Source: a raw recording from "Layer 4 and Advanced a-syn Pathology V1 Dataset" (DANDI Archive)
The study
Alpha-synuclein preformed fibrils, which seed Lewy-like aggregates, were injected into mouse primary visual cortex (V1), and neuronal calcium was imaged there in vivo, in layer 4 (Scnn1a-Cre:GCaMP8s mice, 3-6 months after injection) and at an advanced stage of pathology (Thy1-jRGECO1a mice, 11-13 months).

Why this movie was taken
It is a spontaneous activity run in live Thy1-jRGECO1a mouse 1127, 13 months after injection; the file does not say whether it got fibrils or was a control. Two-photon imaging in V1 at 10 Hz. jRGECO1a is a red calcium indicator in excitatory neurons; it brightens when they fire and does not label aggregates. Left: fluorescence, fixed contrast. Right: same field, rise above each pixel's 30th percentile in this clip (dF/F), black 0% to white +56%; fine speckle is noise and embossed edges are tissue motion. The clip covers 0-59.6 s in 150 frames, 4 raw frames averaged into each (0.4 s apart), from raw frames 759-1358 of 3000. Frames were rigidly aligned (largest shift 3 px) and smoothed in time and space, so brief events are blurred; bleaching was not corrected. Spatial scale is not recorded; the picture may be rotated or mirrored.

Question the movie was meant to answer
What spontaneous calcium activity, if any, do excitatory neurons in this field show, where and when, and can it be told from noise and tissue motion?

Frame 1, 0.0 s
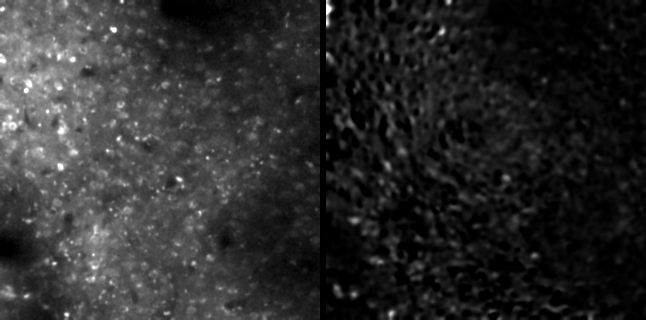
The tissue is primary visual cortex of a living, ageing mouse, where excitatory neurons carry jRGECO1a in their cytoplasm. Many cell bodies appear as small rings, probably because the nucleus holds little indicator, and they sit in a diffuse glow of dendrites and axons. Blood vessels hold no indicator and shade what lies beneath, which probably explains the large dark patches at the field's margins. The smallest bright specks need not be active cells: in other work jRGECO1a accumulates in lysosomes, and aged neurons build up autofluorescent lipofuscin.

When a neuron fires, calcium enters through voltage-gated channels, binds the indicator and brightens the cell within tens of milliseconds; pumps then clear it over roughly a second. Without a stimulus, such firing reflects ongoing network activity and arousal. The run asks whether that activity persists 13 months after injection, though neither aggregates nor treatment group can be read from this signal.

At this moment no neuron is clearly firing. The dF/F signal is mostly paired dark and bright edges beside cells, strongest in the brighter tissue, as expected if the brain is slightly displaced. A few compact bright spots could be active somata, but only a rise and decay in place would show that.

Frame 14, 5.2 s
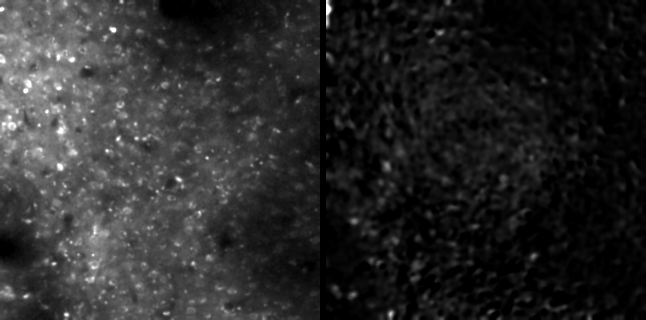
No neuron fires a recognisable calcium transient over these 5 s: no soma brightens and then decays in place, and the rings and bright cells keep their brightness. What changes is the tissue's position. The paired dark and bright edges beside cells fade gradually across the brighter tissue, many together, as the field slides by less than a cell's width and cells spread very slightly apart. The clip's own average sets the baseline, so this is slow drift rather than recovery from a movement. Calcium entry would instead light individual cells, or the whole neuropil, with a fast onset.

The few compact spots noted earlier stay lit in the same places throughout, some dimming slightly. A single jRGECO1a transient in these mice should halve in about 0.15 s (PMC6181368), so these are not isolated spikes or short bursts. They are probably structures sitting slightly differently in the focal plane, or bleaching slowly, though sustained firing in a few cells cannot be excluded. Sparse firing could also be missed, since excitatory cortical neurons are often silent for seconds and averaging blurs brief events.

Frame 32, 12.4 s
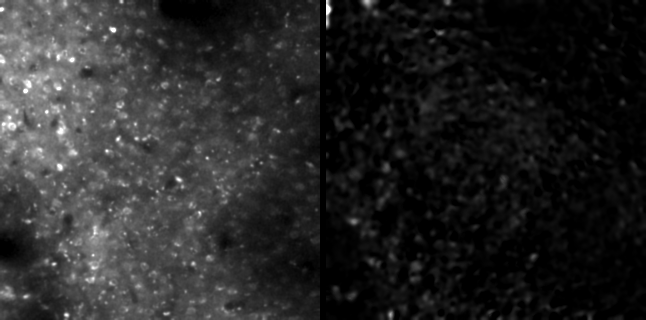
One neuron has probably begun to fire, while the rest of the population stays quiet. A compact spot at the field's upper margin starts to brighten at 11.2 s, reaches 15% above its resting level by 11.6 s and about a third above it by 12.4 s. It brightens as a filled spot with a faint extension into the field, and neighbouring cells neither shift nor brighten with it. A soma with part of a dendrite, taking up calcium during repeated spikes, would look like this. The border cuts through the spot, so its shape is incomplete, but the tissue is steady as it rises, and a structure sliding into view is therefore less likely.

Earlier, dark and bright edges sharpen beside many cells at once, strongest around 8.8 s, and largely fade by 11.2-12.4 s. Their shared slant marks displacement rather than calcium. The sudden part comes from the frame alignment stepping by about a pixel, so it does not show that the brain jerked; the tissue itself drifts slowly.

The persistent spots remain lit, which again argues against brief bursts. A faint diffuse lift in the central neuropil also persists without a sharp onset, so slow focal drift or bleaching explains it better than a synchronous network event.

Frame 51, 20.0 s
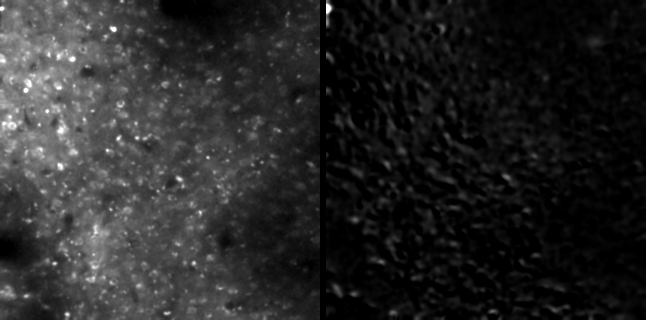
Two neurons appear to fire here, while the rest show no recognisable transients. The cell at the upper margin holds about 30% above rest until 15.6 s, falls to half of that by about 17 s and is under 10% by 18.4 s, all in place. Calcium from a single spike should halve in about 0.15 s in these mice (PMC6181368), so a plateau of more than 3 s would need repeated spiking, and the slow fall a tapering or poorly cleared load. The border still hides part of the cell, so firing is likely rather than proven.

A second, clearer event follows well inside the field, in dim tissue beyond the dark patch at the upper margin. A rounded, soft spot of soma-like size appears at 19.2 s, peaks at 19.6 s about a quarter above rest and has begun to fall by 20.0 s. It fills in without a dark partner and its neighbours stay flat, as expected when one neuron, probably slightly out of focus, fires a short burst.

Slanted edges also appear abruptly beside many cells by 20.0 s, strongest in the brighter tissue. They follow a step in the frame alignment after slow drift, and are not a population burst. The persistent spots and the central neuropil lift weaken gradually, probably through focal drift or bleaching.

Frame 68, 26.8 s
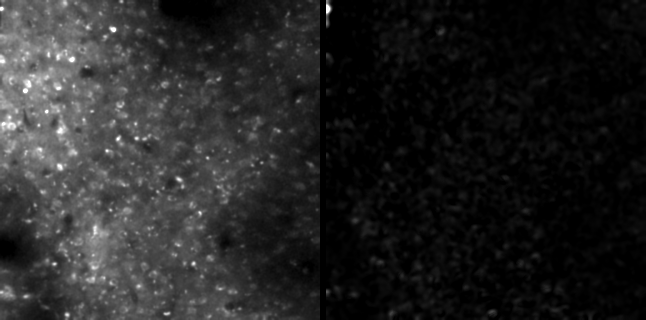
The neuron in the dim tissue clears its calcium and the population returns to quiet. Its rounded spot falls from about 22% above rest at 20.0 s to 13% by 20.4 s, lingers near 10% until 21.2 s and reaches baseline by 21.6 s. A fast rise followed by a decay of under 2 s, in one place and in no neighbour, is what a brief burst should produce; the shoulder near 20.8 s suggests a few later spikes. The upper-margin cell sinks to baseline by about 22 s. No other soma shows a rise and decay of its own.

The slanted edges have largely faded by 22.4 s, return more weakly at 23.2 s and are nearly gone by 26.8 s. These switches are mostly the frame alignment flipping between neighbouring pixels around a slow tissue drift, so they say little about body movement.

A compact spot in the central field weakens, returns and fades with those displacements, and is probably a bright structure shifting slightly rather than a neuron bursting. The corner signal stays lit and says little about firing. The quiet frame at 26.8 s also shows no synchronous neuropil event, though sparse single spikes could still be missed.

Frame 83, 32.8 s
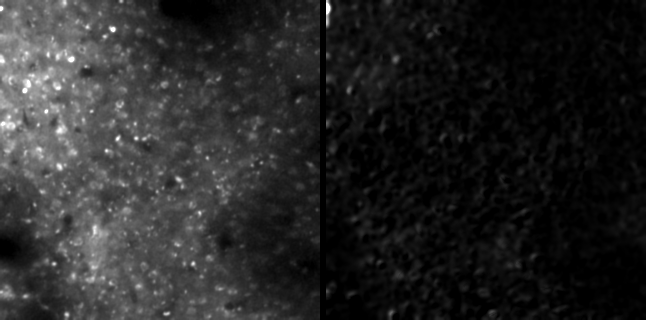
A second place inside the field may now be active, though less securely than the earlier rounded transient. Near the left margin, in dim tissue beside a dark vessel-like patch, a soft patch of jRGECO1a signal emerges from 27.6 s, holds about 11% above baseline from 29.2 to 31.2 s and falls to less than half of that by 32.0 s. It rises in place, as a filled patch without a paired dark edge, so repeated firing in an out-of-focus neuron or a small clump of neuropil is plausible. It was about as bright in the first 10 s, though, and slow focal drift, or a vessel narrowing and shading the tissue less, could also produce it.

The bright upper tissue lifts by about 5% over the same seconds. Its bright cells and specks rise at least as much in proportion as the neuropil between them, which fits a change in focus or light reaching the tissue better than calcium in the neuropil.

From 31.6 s the field shifts by a fraction of a pixel: slanted edges return across many cells, and compact spots light up together beside bright somata, strengthening at 32.8 s. This is displacement, at least partly from frame alignment, rather than firing.

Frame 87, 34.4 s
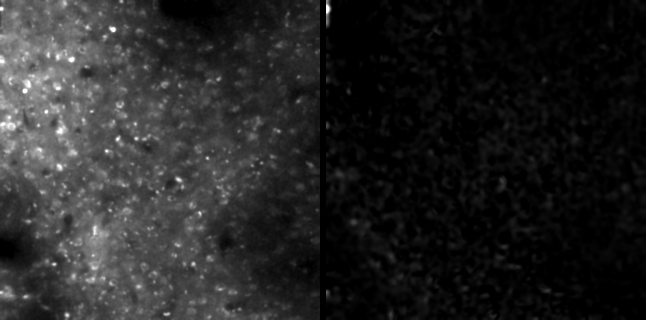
The excitatory neurons show no clear new firing as the displaced edges fade across many cells by 33.6 s. A compact spot in the bright upper tissue dims with them and is gone by 34.0 s, while another near the left margin only weakens. Calcium clearance could dim a soma over this time, but spots that rise and fall with displacement are more likely bright structures changing position or focus.

The soft patch near the left margin never went out completely: it dips to about 5% near 32.4 s and climbs back to about 9% by 33.6-34.0 s. It stays when displacement is allowed for, so sliding alone does not explain it, and repeated firing remains possible. The bright upper tissue dips and recovers at nearly the same moments, however, so a shared change in focus or vessel shading is at least as likely.

The bright upper tissue then falls to baseline by 34.4 s while the central neuropil and the dim tissue at the opposite margin keep a faint lift, so the change is uneven across the field. A bright cell beside a small dark gap in the central field lifts only at 34.4 s, too briefly to call firing.

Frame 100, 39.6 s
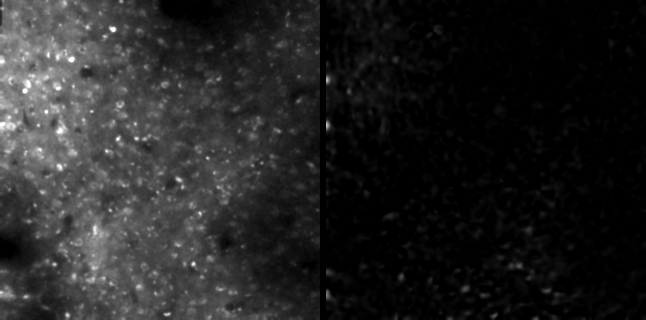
No excitatory neuron shows a convincing transient over these 5 s. The cell that lifted beside the dark gap dims by 36.0 s without a clear decay of its own. Slanted edges spread across many cells, peaking around 36-37 s, but they follow another one-pixel step of the frame alignment after slow drift, so they do not mark a sudden brain movement. The soft patch near the left margin falls to about 3% by 36.0 s and stays faint.

The whole field dims by about 3% between 32.8 and 36.0 s, and the bright upper tissue partly recovers by 37.6 s and fluctuates afterwards. Somata, specks and neuropil dim together, so a small change in focus or in light absorbed by blood is more likely than synchronous silence or input.

Two compact spots at the left border strengthen from about 36 s, just as the alignment step fills in that border; they are bright structures cut by the edge. The corner signal fades because a dark strip at the edge of the scan has moved into view there: its earlier glow was ordinary tissue. Neither bears on firing, and neither weakens the earlier upper-margin event, which rose and fell without such a step at its onset.

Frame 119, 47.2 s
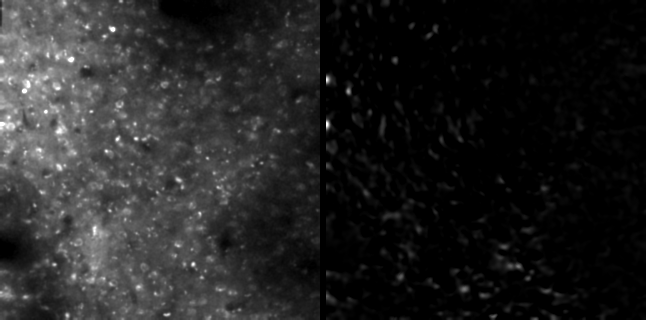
The field stretches slowly and steadily over these 7.6 s, and no excitatory neuron shows a transient that can be separated from that change. Cells move apart from one another in all directions, by roughly 0.1% of their spacing, continuing the gradual spread of the preceding half minute rather than starting a new deformation. A slow sideways drift adds to it, and edges beside cells are sharpest at 47.2 s. Their direction differs between the upper and lower field because outward displacement points a different way in each place; rotation is minor. Gradual tissue swelling or a slow change in depth could spread cells like this, as could drift in the scanning itself, and none is measured.

One elongated signal, beside a small dark gap that is probably a vessel, strengthens steadily without decaying. A bright cell sliding relative to the gap explains it better than spiking. The left-border spots are cut by the edge and say nothing about firing. Compact signals in the lower field brighten gradually, as if that tissue were coming into focus.

The upper-margin cell shows a weak lift to about 11% at 41.6 s that fades by about 46 s. This could be renewed firing, but it rises slowly and is too faint to separate from drift.

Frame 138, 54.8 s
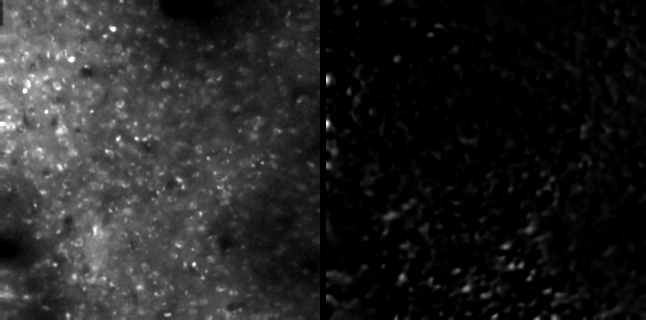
The cells keep spreading apart, again with no clear neuronal transient. The steep edges in the bright upper tissue vanish between 47.2 and 48.4 s because the frame alignment steps sideways after the slow drift; the whole field moves together, and the stretching itself is not released but grows through 54.8 s. The elongated signal beside the vessel-like gap disappears at the same step, so it was displacement of a bright cell and not calcium clearing.

One small spot in the lower central field brightens by about 10% at 48.0 s and is gone by 48.8 s. A brief burst could do this, but it coincides with the step, so it cannot be called firing.

Compact signals in the lower field, including a close pair, strengthen gradually and stay lit through 54.8 s. Their brief shared dip around 51.2 s is another flicker of the alignment. They keep brightening when displacement is allowed for, and detail in that part of the field sharpens while neighbouring parts blur. This tissue is probably coming slowly into focus as its depth changes, bringing somata or indicator-rich specks into the plane. Sustained firing cannot be excluded, but independent bursts would rise and decay at different times. The left-border spots are smeared by edge filling and cannot be interpreted.

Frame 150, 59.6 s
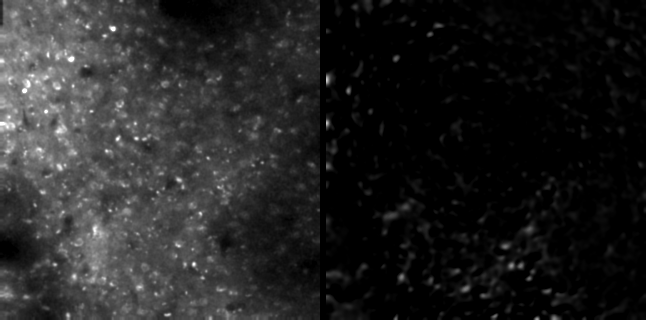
The run ends with no convincing new firing and with the cells still spreading apart. Edges appear across many cells in the upper and central tissue at 55.6 s, largely fade by 56.4 s, return at 57.2 s and subside by 58.0 s. These flickers are the frame alignment stepping back and forth by about a pixel, and a population burst should in any case fill somata and neuropil rather than outline them.

The lower-field pair and its neighbours remain lit through both steps, having brightened gradually, so a slow change of depth is still likelier than independent bursts. An elongated soft patch to one side of them weakens slightly and recovers, following position. The upper-margin cell lifts again by about 10% at 57.6-59.6 s, but this follows the alignment steps, so renewed firing is uncertain.

Over the minute, two events look most like calcium: the rounded transient in dim tissue at 19.2-21.6 s, and the upper-margin cell from 11.2 s to about 20 s. The soft left patch remains unconfirmed. Slow drift, stretching and focal change account for most of the rest. Sparse or single spikes could still be missed, and disease effects cannot be inferred.

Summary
Excitatory neurons in this ageing mouse's V1 carry jRGECO1a in their cytoplasm. Firing admits calcium, which should brighten a whole soma briefly before pumps clear it. Over this minute firing is very sparse. One rounded spot of soma-like size, in dim tissue, rises about a quarter above rest from 19.2 s, peaks at 19.6 s and clears by 21.6 s, as a short burst in one neuron should. A cell cut by the upper margin rises by about a third between 11.2 and 12.4 s, holds until 15.6 s and fades over several seconds, probably through repeated spiking. A soft patch near the left margin (27.6-31.6 s, again 33.2-34.8 s) is less certain. The rings, bright specks and vessel-like gaps persist. The field drifts slowly and its cells spread apart by about 0.8% over the minute, without release. The abrupt edges at 8.8, 20.0, 36-37, 48 and 55-57 s come mostly from frame alignment stepping by about a pixel. Lower-field spots brighten gradually from about 36 s, probably as that tissue comes into focus.

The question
Yes, in part. One transient is clearly separable from noise and tissue motion: the 19.2-21.6 s spot is far larger, relative to local noise, than any downward fluctuation, fills in without a dark partner and decays in place. The upper-margin event is probable, since it rises while the tissue is steady, but the border hides part of the cell. No in-focus ring-shaped soma shows a comparable rise, and no synchronous population event is seen. Another spontaneous run of the same mouse at the same age, in a field that looks different, shows several neurons rising repeatedly by 35-45%, so the indicator and the method can report activity. Silence is not shown: rises of about 20% lasting one or two averaged frames should be found, but rises of 10% or less would mostly be missed, and single spikes halve in about 0.15 s in these mice (PMC6181368). Disease effects cannot be judged.

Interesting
1. Many small specks stay bright throughout. jRGECO1a is known to accumulate in lysosomes (PMC4846379, PMC6181368), and autofluorescence rises in neurons of ageing mouse cortex (PMC10067636). I am moderately confident that most do not report firing, but unsure of their identity. Spectral or lifetime imaging, then LAMP1 and phospho-synuclein staining, would test this.

2. The field expands almost equally in all directions, at a constant rate for the whole minute, while detail sharpens in one lower region and blurs around it. Slow swelling, a change in depth or scanner drift could do this. I am confident of the stretching, not its cause. Repeated depth stacks, labelled vessels and a fixed test sample would separate these.

3. The clearest transient lies in dim tissue, and the other two candidates lie at the border or beside a vessel-like shadow, where displays and cell outlines hide activity. The soft left patch could be repeated firing in an out-of-focus neuron, but it brightens and dips with the neighbouring tissue, so confidence is low. Unaveraged frames, the full 3000-frame run, and volumetric imaging with a calcium-insensitive marker would test it.

